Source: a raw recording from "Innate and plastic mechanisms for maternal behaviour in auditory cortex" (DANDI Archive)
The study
The authors image calcium in excitatory or inhibitory neurons of the auditory cortex of female mice while playing pure tones, recorded pup distress calls, or calls morphed in tempo. They ask how much of the cortex's sensitivity to pup calls is innate, and how experience with pups and oxytocin shape it.

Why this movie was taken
It is one of many recordings, made so that responses to sounds could be compared before and after virgins are co-housed with a mother and litter. This C57BL/6 female is pup-naive, at baseline. Pure tones were played, but their times and frequencies are not stored with the clip. One grey panel shows two-photon imaging in vivo of a calcium indicator (type not recorded) in excitatory neurons; a cell brightens as calcium rises with firing. The clip lasts 58.62 s (230 frames, about 0.26 s apart), an excerpt from raw frames 513-746 of 910. A running mean of 5 frames (1.3 s) and slight smoothing blur fast events; fine flicker is photon noise. Motion and bleaching are uncorrected. Contrast is fixed; scale is not recorded, and orientation may be rotated or mirrored. The clip was not chosen for its content and may be uneventful.

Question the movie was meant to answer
Which excitatory neurons, if any, change their calcium signal while tones are played to a naive virgin, and when?

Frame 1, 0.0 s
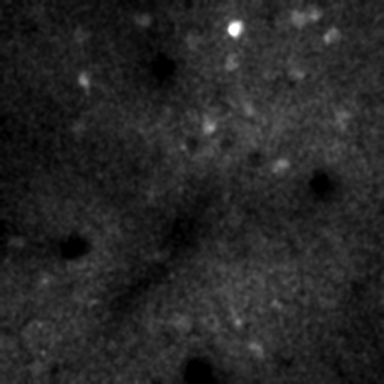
This is a patch of auditory cortex in a living, pup-naive female, where excitatory neurons carry a calcium indicator. Tones reach these cells through the auditory thalamus and local recurrent connections; when a neuron spikes, voltage-gated channels admit calcium, the indicator brightens within a fraction of a second, and the signal then fades as calcium is pumped out and buffered. In other work, auditory cortical neurons are often sparse and unreliable responders, each favouring certain frequencies, with inhibition keeping firing brief. The experiment asks which cells respond before any maternal experience.

At this moment most of the network looks quiet: roughly a dozen or so cell bodies stand modestly above a diffuse haze of neuropil, the mixed dendrites and axons. One soma is far brighter than the rest, either because it is firing or because it holds excess indicator or chronically high calcium; a single frame cannot separate these. A paler cell nearby has a dimmer centre, consistent with indicator kept out of its nucleus. The large dark round gaps are probably blood vessels in cross-section, the long dim band probably the shadow of a vessel nearer the surface, and the smaller dark discs probably unlabelled cells. This is the baseline against which later brightening can be judged.

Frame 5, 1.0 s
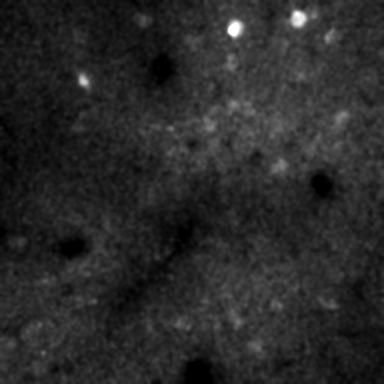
One excitatory neuron has probably begun to fire, just as activity builds in the neuropil around it. The larger soma of the close pair beside the brightest cell climbs from a modest glow to nearly that cell's level, rising in each successive frame, while its immediate partner dims slightly. A spike burst letting in calcium through voltage-gated channels would produce this; the running mean stretches the rise, so its true onset was probably sharper. Tone drive or spontaneous activity could both explain it, as tone times are unknown.

The small soma on the opposite side of the field brightens more modestly. The neuropil of the active group, the part of the field with most bright cells, rises by about a sixth, probably because many dendrites and axons there carry calcium together. The neuropil beyond the vessel shadow stays flat, so a change in illumination or detector gain cannot be the cause. A central soma fades and small patches appear beside it, so slight movement of tissue through the focal plane may add to the weakest changes. The brightest soma stays near the display ceiling, so its activity remains unresolved.

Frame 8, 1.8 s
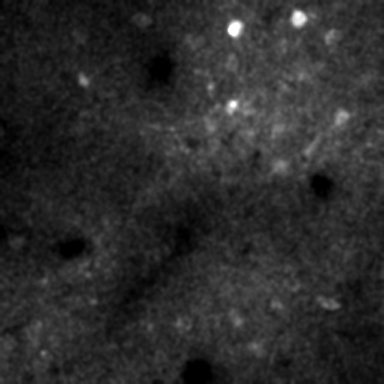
A shared surge of activity runs through the active group, and a second excitatory neuron probably fires on top of it. The neuropil there is now about a third above its usual level, while the neuropil beyond the vessel shadow has barely changed, so many local dendrites and axons are probably driven together, by a tone or by a spontaneous population event. Within this surge a small central cell body climbs in every frame to become one of the brightest structures here, far more than its neighbours, so it probably spikes itself. The neuron that brightened earlier holds its level, from continued firing, slow calcium clearance or the running mean.

The small soma across the field does the reverse, dropping quickly and then more slowly, as expected if a brief burst ended and its calcium was being removed. Not every cell therefore follows the surge.

A thin straight process, probably a dendrite, emerges in line with a soma whose own signal about doubles. The two rise with the neuropil, which favours calcium entering cell and dendrite together. The vessel shadow and small dark discs also change shape, so a focal shift may contribute.

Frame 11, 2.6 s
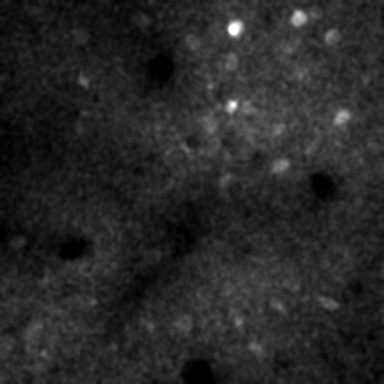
The shared surge is dying down and no new strong firing is evident. The neuropil of the active group has lost about two thirds of its rise since 1.8 s, as expected when synaptic and dendritic activity stops and calcium is removed. The two neurons that brightened earlier are probably past their peak: the neuron beside the brightest cell loses nearly a third of its signal, and the small central one slips a little after about 2.0 s. This would fit spiking that has slowed, with calcium pumped out and buffered more slowly than it entered. The small soma across the field keeps sinking toward the neuropil.

The straight process fades along with the neuropil, although the soma in line with it stays bright. Dendrites can clear calcium faster than somata, so this fits a dendrite that took part in the surge. Several dim somata become better outlined as the haze thins, partly because their surroundings darken, and one emerges at the edge of the vessel shadow. Tissue movement in depth could also expose them, so they remain weak evidence of firing.

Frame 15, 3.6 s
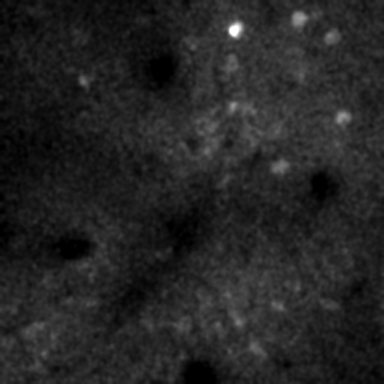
The small central neuron has probably stopped firing and is clearing its calcium. Its soma dims in each successive frame, from nearly the brightest in the field to only modestly above the neuropil, completing a rise and fall of about 2.5 s. That course fits a short spike burst whose calcium is then pumped out and buffered, and supports the earlier reading that it was past its peak. The running mean broadens the transient, so firing itself was probably briefer. The neuron beside the brightest cell fades more gently, perhaps because sparse spikes still admit calcium.

No new strong responder appears. Several faint somata lose their outlines, the soma near the large vessel shows a notched, dimmer part, and patchy neuropil emerges around the central cells. These mixed changes suggest further movement in depth, which may exaggerate the central neuron's fall, though its loss far exceeds that of its neighbours. The brightest soma stays near the display ceiling.

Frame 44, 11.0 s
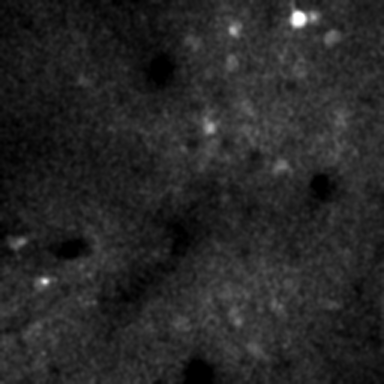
The active set turns over again, beginning with a widespread but weak neuropil surge. It peaks near 7 s, about 5 s after the first, and is strongest this time on the quiet side of the field, where the haze rises by nearly a fifth; a shared input of a different pattern, such as another tone, or a spontaneous event could do this. As it subsides, individual excitatory neurons fire in sequence. By 8.4 s a central neuron, a neighbour of the one that fired earlier, rises abruptly, peaks near 9.2 s and has lost half its signal by 11.0 s, as expected from a burst followed by calcium clearance. The small partner of the close pair also peaks near 8.4 s. Its larger neighbour then fires again, reaching the display ceiling at 11.0 s with a thin process, probably a calcium-filled dendrite, leaving its soma. Different tone preferences could stagger these cells, but so could spontaneous firing.

The originally brightest soma declines steadily, so its glow was probably at least partly activity-related calcium rather than only excess indicator. Beside the large vessel across the field, a triangular soma peaks near 10.4 s, probably by spiking, and a small neighbour brightens sharply by 11.0 s. The neuropil is level during these later somatic events.

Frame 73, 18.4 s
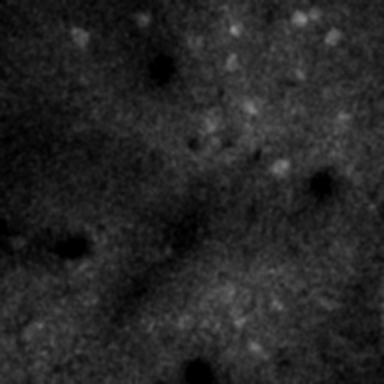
The neurons that fired around 11 s clear their calcium at different speeds, while the neuropil brightens elsewhere in turn. The small soma beside the vessel across the field loses most of its signal by 13.6 s, consistent with one brief burst followed by pumping and buffering. The larger cell of the close pair stays bright to 14.8 s and nears the level of its neighbours only by about 17 s. Further sparse spiking probably prolongs that decline, although a larger calcium load could also do so, and the display ceiling hides its true peak. The central soma fades too.

The haze on the quiet side rises by about a sixth near 14 s, and the haze beyond the vessel shadow does so near 17.2 s, each while the active group stays almost level. Local dendrites and axons are therefore probably driven region by region, as inputs tuned to different frequencies could do.

By 18.4 s a previously faint soma stands out near the large vessel on the quiet side of the field, with a second weaker one nearby; a central cell also brightens. These may be new firing, perhaps tone-driven. However, vessels shift slightly, and the weaker cell had appeared briefly at 13.6 s, so movement in depth could contribute.

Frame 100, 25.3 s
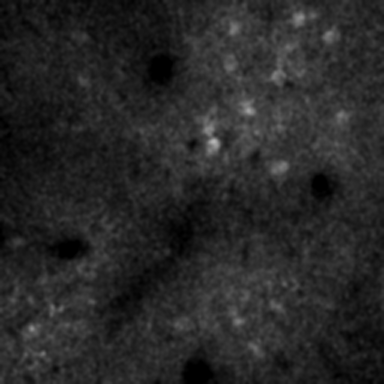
The larger neuron of the close pair has probably fired a third time. It reaches the display ceiling at 19.5 s and stays there at 20.7 s, then loses most of that signal by 22.0 s, faster than after its 11 s event, probably because this burst was shorter or let in less calcium. Its neighbours barely change, so the rise belongs to that cell. Its three events fall roughly 9 s apart, which could reflect a recurring preferred tone or chance. Across the field, the small soma beside the vessel flashes again near 19.5 s, overlapping with it.

The neuropil beyond the vessel shadow swells again by about a sixth near 22.3 s, some 5 s after its last rise, while the active group's neuropil barely moves. A repeated regional input would explain this, but spontaneous activity could too.

The two quiet-side somata that stood out at 18.4 s fade over several seconds, consistent with calcium clearance or drift in depth. By 25.3 s a central soma between two unlabelled discs brightens abruptly, probably by spiking, while two neighbours rise more modestly. A soma with a thin process also appears, and the neuropil rises by roughly a tenth in the active group, on the quiet side and across the field. That fits a group activation, although vessel and disc outlines change too, so focal shift may explain part of it.

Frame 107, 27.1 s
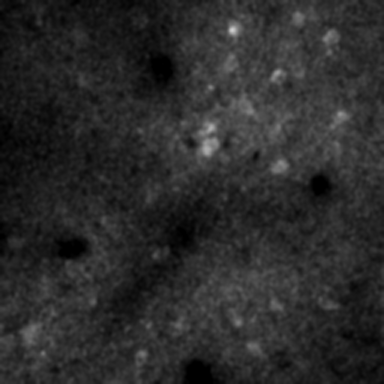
A second broad surge now spreads through the neuropil while one neuron fires again. The haze in the active group and on the quiet side is about a fifth above its usual level, and across the field about a seventh, which supports a group activation building since 25.3 s. Far less brightening beyond the vessel shadow argues against a change in light or gain. The small soma at the edge of the active group, the same cell that was brightest when the clip began, about doubles from 25.3 s to become the brightest cell by about 26.6 s, then holds. Its renewed rise shows that this cell is active and not merely overfilled with indicator.

The central soma between the unlabelled discs stays bright but broadens into two lobes, already past its peak of about 25.8 s, and the cell touching it sharpens. Continued calcium is plausible, but the plane may also cut them differently. Their neighbour fades into the neuropil, from either calcium clearance or loss of focus.

The soma with the thin process loses that process and becomes ring-like as disc outlines change, so some movement in depth probably accompanies the surge.

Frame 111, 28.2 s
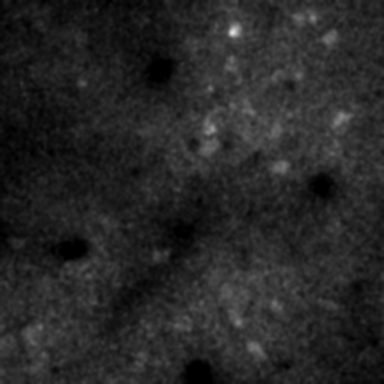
The broad surge ends and the central neuron between the unlabelled discs has probably stopped firing. The active group's neuropil falls from about a fifth above its usual level to almost none within a second, as shared synaptic and dendritic calcium is cleared. The central soma keeps dimming, from one of the brightest at 27.1 s to only modestly above the neuropil, about 3 s after its abrupt rise. The cell touching it instead dips slightly and then recovers as a compact bright spot, so the loss is not shared by the pair. The originally brightest soma, at the edge of the group, dips slightly around 27.5 s, then brightens again by 28.2 s, perhaps because it spikes once more. The small partner of the close pair also starts to rise from about 27.9 s, probably with spikes of its own, since its larger neighbour does not rise.

Movement in depth may exaggerate some changes. The ring-like soma breaks into a faint arc while the unlabelled disc beside it enlarges, so the focal plane is probably leaving that cell rather than the cell only losing calcium.

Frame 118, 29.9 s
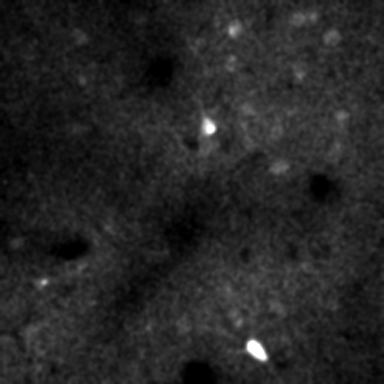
Two widely separated excitatory neurons probably fire almost together, and without any neuropil surge. On the far side of the vessel shadow, a modestly bright elongated soma starts rising by 28.7 s and reaches the display ceiling by 29.2 s. The central neuron that fired near 9 s, touching the soma that just faded, jumps by 29.2 s and keeps brightening, while its partner fades further. Large, cell-restricted rises fit spike bursts opening calcium channels; the running mean blurs their order. A small soma near the vessel across the field also brightens by 29.2 s, more weakly. A shared tone could recruit such scattered cells, but so could spontaneous activity.

The central soma gains a tapering process, probably a calcium-filled dendrite. Fine processes near the elongated cell emerge at 29.2 s and weaken by 29.9 s, but small dark discs change too, so movement in depth may expose them. The originally brightest soma and the small partner of the close pair fade after about 28.9 s, probably as spiking slows and calcium is cleared. Neuropil in the active group stays at baseline, unlike at 27 s, so somata can fire together without a broad local input being visible.

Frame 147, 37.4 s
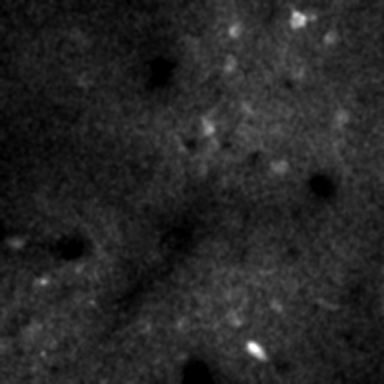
The two neurons that fired together near 29 s now part ways, each with a second burst at a different time. The central one dims until about 31.5 s, climbs back to a second peak near 33 s, then falls steadily to a modest glow by 37.4 s, as expected if renewed spiking stopped and calcium was then cleared. The elongated cell keeps falling to about 34 s and only then recovers to the display ceiling at 35-36 s before fading. Second bursts about 2.5 s apart weaken the idea of one sustained shared drive, though a common trigger at onset remains possible.

Others probably fire in turn. The triangular soma beside the vessel across the field brightens sharply at 33.8 s and fades over seconds, and its small neighbour flashes near 33 s and again near 37 s. The larger neuron of the close pair then rises at 36.1 s and strongly at 37.4 s, some 17 s after its last event, so the earlier 9 s spacing was not a steady rhythm.

The central neuron's ring-like partner and another nearby soma sharpen around 34.8 s as disc outlines change, so weak firing or movement in depth may explain them. The neuropil stays level throughout.

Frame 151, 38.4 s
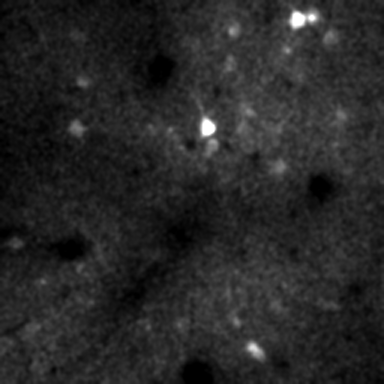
Several scattered excitatory neurons now probably fire within about a second, a broader somatic coincidence than the pair near 29 s. The central neuron climbs in every frame from a modest glow to the display ceiling, too large a change for focal drift alone. A thin process extends from its soma, probably a dendrite filling with calcium as spikes spread back into it. The larger neuron of the close pair also reaches the ceiling, and its small partner rises steeply as a separate bright spot, so spillover from its neighbour cannot be the whole explanation.

On the quiet side of the field, two somas emerge from about 37.9 s. They are not the pair that stood out at 18.4 s: one is the small soma that flashed near 1 s, and the other lay near the neuropil level until now. Near-simultaneous rises in cells this far apart hint at a shared input, possibly a tone, recruiting a new combination. The ring-like partner sharpens modestly, and a shift in depth could explain that. Meanwhile the elongated cell fades, probably clearing calcium. The active group's neuropil rises by under a tenth, far less than in the surges near 2 and 27 s.

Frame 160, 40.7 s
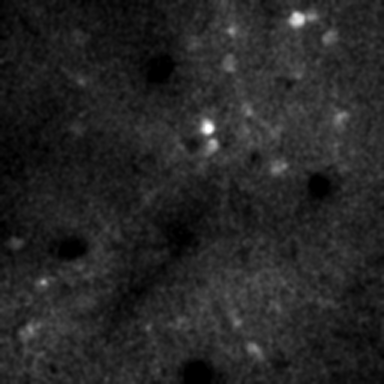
The scattered cells that lit up together have probably stopped or slowed firing and are clearing calcium, with no sign that the activity spread into a wider response. The central soma stays at the display ceiling until about 39.4 s, then shrinks to a smaller bright core. Its process fades first, between 38.9 and 39.4 s, as expected if a thin dendrite, with more membrane per volume, extrudes calcium faster. Both cells of the close pair fall, the small partner further, and the elongated cell keeps fading.

The quiet-side pair fades by about 39.9 s, within roughly 2 s of its rise, as a short burst followed by clearance would produce.

The central neuron's lower partner brightens as its neighbour declines, peaking near 39.9 s, perhaps from delayed spikes. Across the field, the small soma beside the vessel and the triangular one rise modestly. Because other faint somas sharpen and disc outlines change, a shifting plane could explain the weaker of these late rises.

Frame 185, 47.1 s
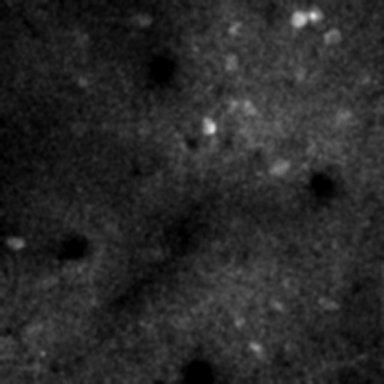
Four scattered excitatory neurons probably fire together between 42.7 and 44.0 s. The central neuron, whose signal had kept falling until then, jumps back to the display ceiling; the elongated cell beyond the vessel shadow brightens sharply, as does the small partner of the close pair. The small soma beside the vessel across the field nearly doubles by about 43.3 s. The larger cell of the close pair rises only mildly and a little later, so the partner's jump is its own. The neuropil rises by less than a tenth, mainly in the active group and beyond the shadow. The central and elongated cells also rose together near 29 s, which makes a shared input more plausible, possibly a tone, although the elongated cell was fading when the central one fired at 38 s.

They then diverge: the elongated cell falls soon after, the central soma dims more gradually, and the partner stays bright until about 46 s, probably reflecting different amounts of continued spiking. The triangular soma across the field peaks later, near 45.1 s, while its small neighbour fades out.

The central neuron's lower partner fades by 44.0 s. By 47.1 s the small central neuron that fired near 2 s and the neuropil around it begin to brighten together, which suggests a new local activation, though focal drift could contribute.

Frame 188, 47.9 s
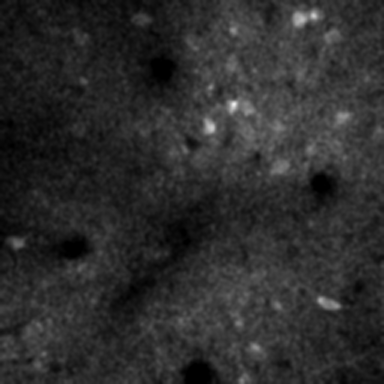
A strong surge sweeps the neuropil and two scattered neurons probably fire within it. The active group's neuropil climbs to about 30% above its usual level, with smaller rises in every other part of the field, so much of the local network is probably driven together. The small central neuron that fired in the surge near 2 s rises again to rival the brightest cells, well above the haze around it. The soma at the far edge of the active group, the straight process in line with it, and a small spot near the central cells also brighten, as they did near 2 s. Recurrence of the same set suggests a repeated input, perhaps the same tone, or a favoured spontaneous pattern.

Beyond the vessel shadow, an elongated soma brightens in every frame. It lies well apart from the elongated cell that fired near 29 and 43 s, which stays dim, so this is a different neuron; it had brightened weakly near 2 and 7.5 s. The running mean hides which cell started first.

The central neuron that fired near 43 s keeps dimming, as if still clearing calcium, so even a broad surge does not recruit every excitable cell. Small dark discs also change, so movement in depth may add to the weaker rises.

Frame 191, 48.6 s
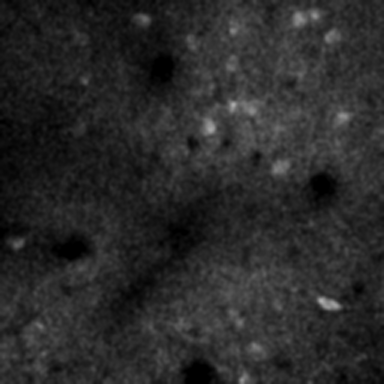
The neuropil surge is subsiding, and the two neurons that rose with it now separate. The active group's haze loses more than half of its rise by 48.6 s, as shared synaptic and dendritic calcium is cleared. The newly active elongated cell beyond the vessel shadow stays near its peak, through continued spiking or calcium not yet cleared, while the small central soma starts to fade after about 48.1 s and by 48.6 s is only modestly brighter than its neighbour. A briefer burst in the central cell would explain this. The neighbour becomes clearer as the haze thins and a small unlabelled disc is outlined nearby, so movement in depth may exaggerate the fall.

The central neuron that was already declining dims further, and both cells of the close pair fade together, as calcium clearance or a shared focal shift would produce. The small spot near the central cells fades with the haze, as it did after the surge near 2 s, so it is probably a process or small cell taking part in the surge. On the quiet side of the field, a faint soma near the large vessel sharpens as the haze thins, which could be weak firing or a moving plane.

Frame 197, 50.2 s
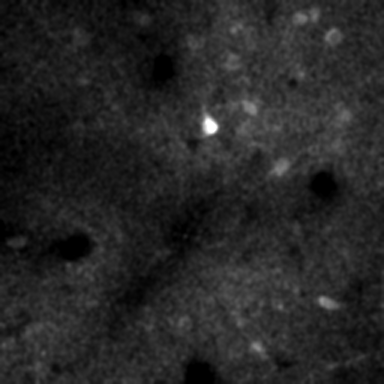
The central neuron that had been clearing calcium since about 43 s probably fires again, this time alone. Its signal stays nearly level until 49.7 s, then jumps to the display ceiling by 50.2 s, and a tapering process, probably its proximal dendrite, brightens with the soma. That fits a burst of spikes opening calcium channels in both. Its strong events, near 9, 29, 33, 38, 43 and now 50 s, are irregularly spaced, so they suggest a readily excitable cell rather than a rhythm; tones may or may not trigger them.

The elongated cell that rose with it near 29 and 43 s stays dim this time, so the two do not share a fixed drive. The other elongated cell, active in the surge at 48 s, falls a little and holds. The neuropil is back near its usual level, so this burst owes nothing visible to a broad local surge. The small central soma sinks toward the neuropil, completing its brief event, while its neighbour brightens slightly and then dims.

One unlabelled disc sharpens as another disappears, and a distant soma becomes ring-like, so movement in depth may contribute to the fading of several weaker cells, including the one near the large vessel.

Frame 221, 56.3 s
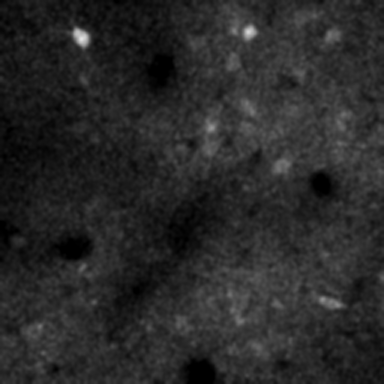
The central neuron completes its burst and clears its calcium while other widely separated excitatory neurons start in turn, so activity again passes between cells. Its soma and tapering process are strongest at about 51.2 s; the process is gone by 53.2 s while the soma stays bright, then sinks to a faint core by 56.3 s. Faster clearance in the thin dendrite fits, as at 38 s, although focal drift could help. The lower partner rises modestly from 51.2 s and outlasts much of its neighbour's fall, so it may have spiked weakly itself. On the quiet side, the soma that flashed with the central neuron at 38 s flashes again, peaking near 51.5 s, so the two may share some input.

At the far edge of the active group, a soma beside the originally brightest cell jumps by 52.2 s and stays high until about 55.3 s. On the quiet side, beyond the large vessel, the faint soma that rose weakly near 19 s brightens abruptly by 54.3 s and holds, probably through sustained spiking. Their 2 s separation argues against one brief shared trigger, but successive tones or spontaneous firing remain possible.

The elongated cell active at 48 s fades by 52.2 s and rises again by 56.3 s, as the neuropil around it swells by nearly a fifth. A local input reaching that region would explain both, with drift a weaker alternative.

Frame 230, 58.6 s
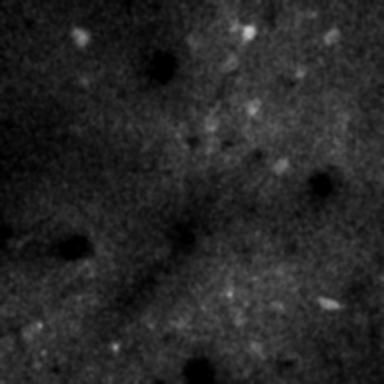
The neuron on the quiet side, beyond the large vessel, probably stops or slows its firing and clears calcium. Its soma stays bright until about 57 s, then dims to about half its peak by 58.6 s. This supports the earlier reading of a sustained burst, since its plateau lasted about 3 s, and its fall is far larger than that of the surrounding neuropil. The central neuron also finishes clearing, its core sinking toward the haze.

The elongated cell that fired at 48 s keeps rising, by more than half, even as the neuropil beyond the vessel shadow falls back from its swelling near 56.3 s. Its rise is therefore its own, probably renewed spiking, rather than haze or drift. The soma beside the originally brightest cell also holds a bright level. A nearby central soma becomes brighter and more compact to about 57.5 s, which could be weak spiking. A few tiny spots appear around the vessel shadow from about 57.1 s, too small for whole somata and possibly processes crossing the plane.

Unlabelled discs sharpen at the same time, so movement in depth may explain the weakest changes. Scattered neurons are still active in a shifting combination as the clip ends. Without tone times, none can be called sound-driven.

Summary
Excitatory neurons in this auditory cortex patch receive thalamic and local recurrent input. Spikes open calcium channels, the indicator brightens, and pumps and buffers then lower calcium. Two kinds of activity appear. Individual neurons, sparse and scattered, fire in shifting combinations. The neuropil also surges as a population, most strongly in the active group near 2, 27 and 48 s (about 20-30%), with weaker or more regional rises near 7, 14, 17, 22, 38, 43 and 56 s. The initially brightest soma declined until 25 s and fired again at 26-29 s, so its glow was at least partly activity. The larger neuron of the close pair rose near 1, 11, 19.5 and 37-38 s. The central neuron fired near 9, 29, 33, 38, 43 and 50 s. Two elongated cells lie beyond the vessel shadow: one rose with the central neuron near 29 and 43 s and alone near 35 s; the other rose near 48 and 56-58 s. A small central neuron fired near 2 and 48 s, both times inside a strong surge. Brief events lasted about 2.5-3 s, others longer, partly stretched by averaging.

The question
The movie answers this partly. It shows which cells probably change and when, as listed above, and strong rises confined to one cell are the best evidence, because several modest somas stay nearly steady throughout. Sideways tissue movement was small, about one pixel, and the regional surges cannot be a change in light, since other regions stay flat at the same moment; movement in depth could still explain the weakest changes. Whether any cell responded to a tone is not answered, because tone times and frequencies are missing. There is one clue. Neuropil surges fall near multiples of about 5 and 10 s, more regularly than expected for random fluctuations of the same smoothness, and in another recording from this mouse, with frequency sweeps, the neuropil surges about every 10 s. Somatic onsets pooled over all cells show no such timing.

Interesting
First, the neuropil surges may mark sounds. Different regions swell at different times, as inputs tuned to different frequencies could produce, and the spacing resembles that of the sweep recording. Spontaneous population events or arousal are alternatives. Confidence is moderate that the surges are real activity and low to moderate that they are sound-driven; test with logged tone times and silent recordings.

Second, the surges near 2 and 48 s recruited the same small neuron, the same edge soma and the same straight process, while strongly active cells such as the central neuron did not join the second one. The same tone may have been repeated, with different cells tuned to other sounds. In other work, even repeats of one sound activate differing sets of auditory cortical neurons (PMC12685297). Confidence is low, with two repeats; test with many repeats of known tones.

Third, the central neuron and the first elongated cell rose together near 29 and 43 s but not at 38 or 50 s, and their second bursts near 33 and 35 s were staggered. They may share some input, or the pairing may be chance. Confidence is low; test with shuffled event times. The central neuron's process also faded before its soma near 39 and 53 s. A thin dendrite may extrude calcium faster because it has more membrane per volume, though drift could hide it; test with fast volumetric imaging and a calcium-independent structural label.

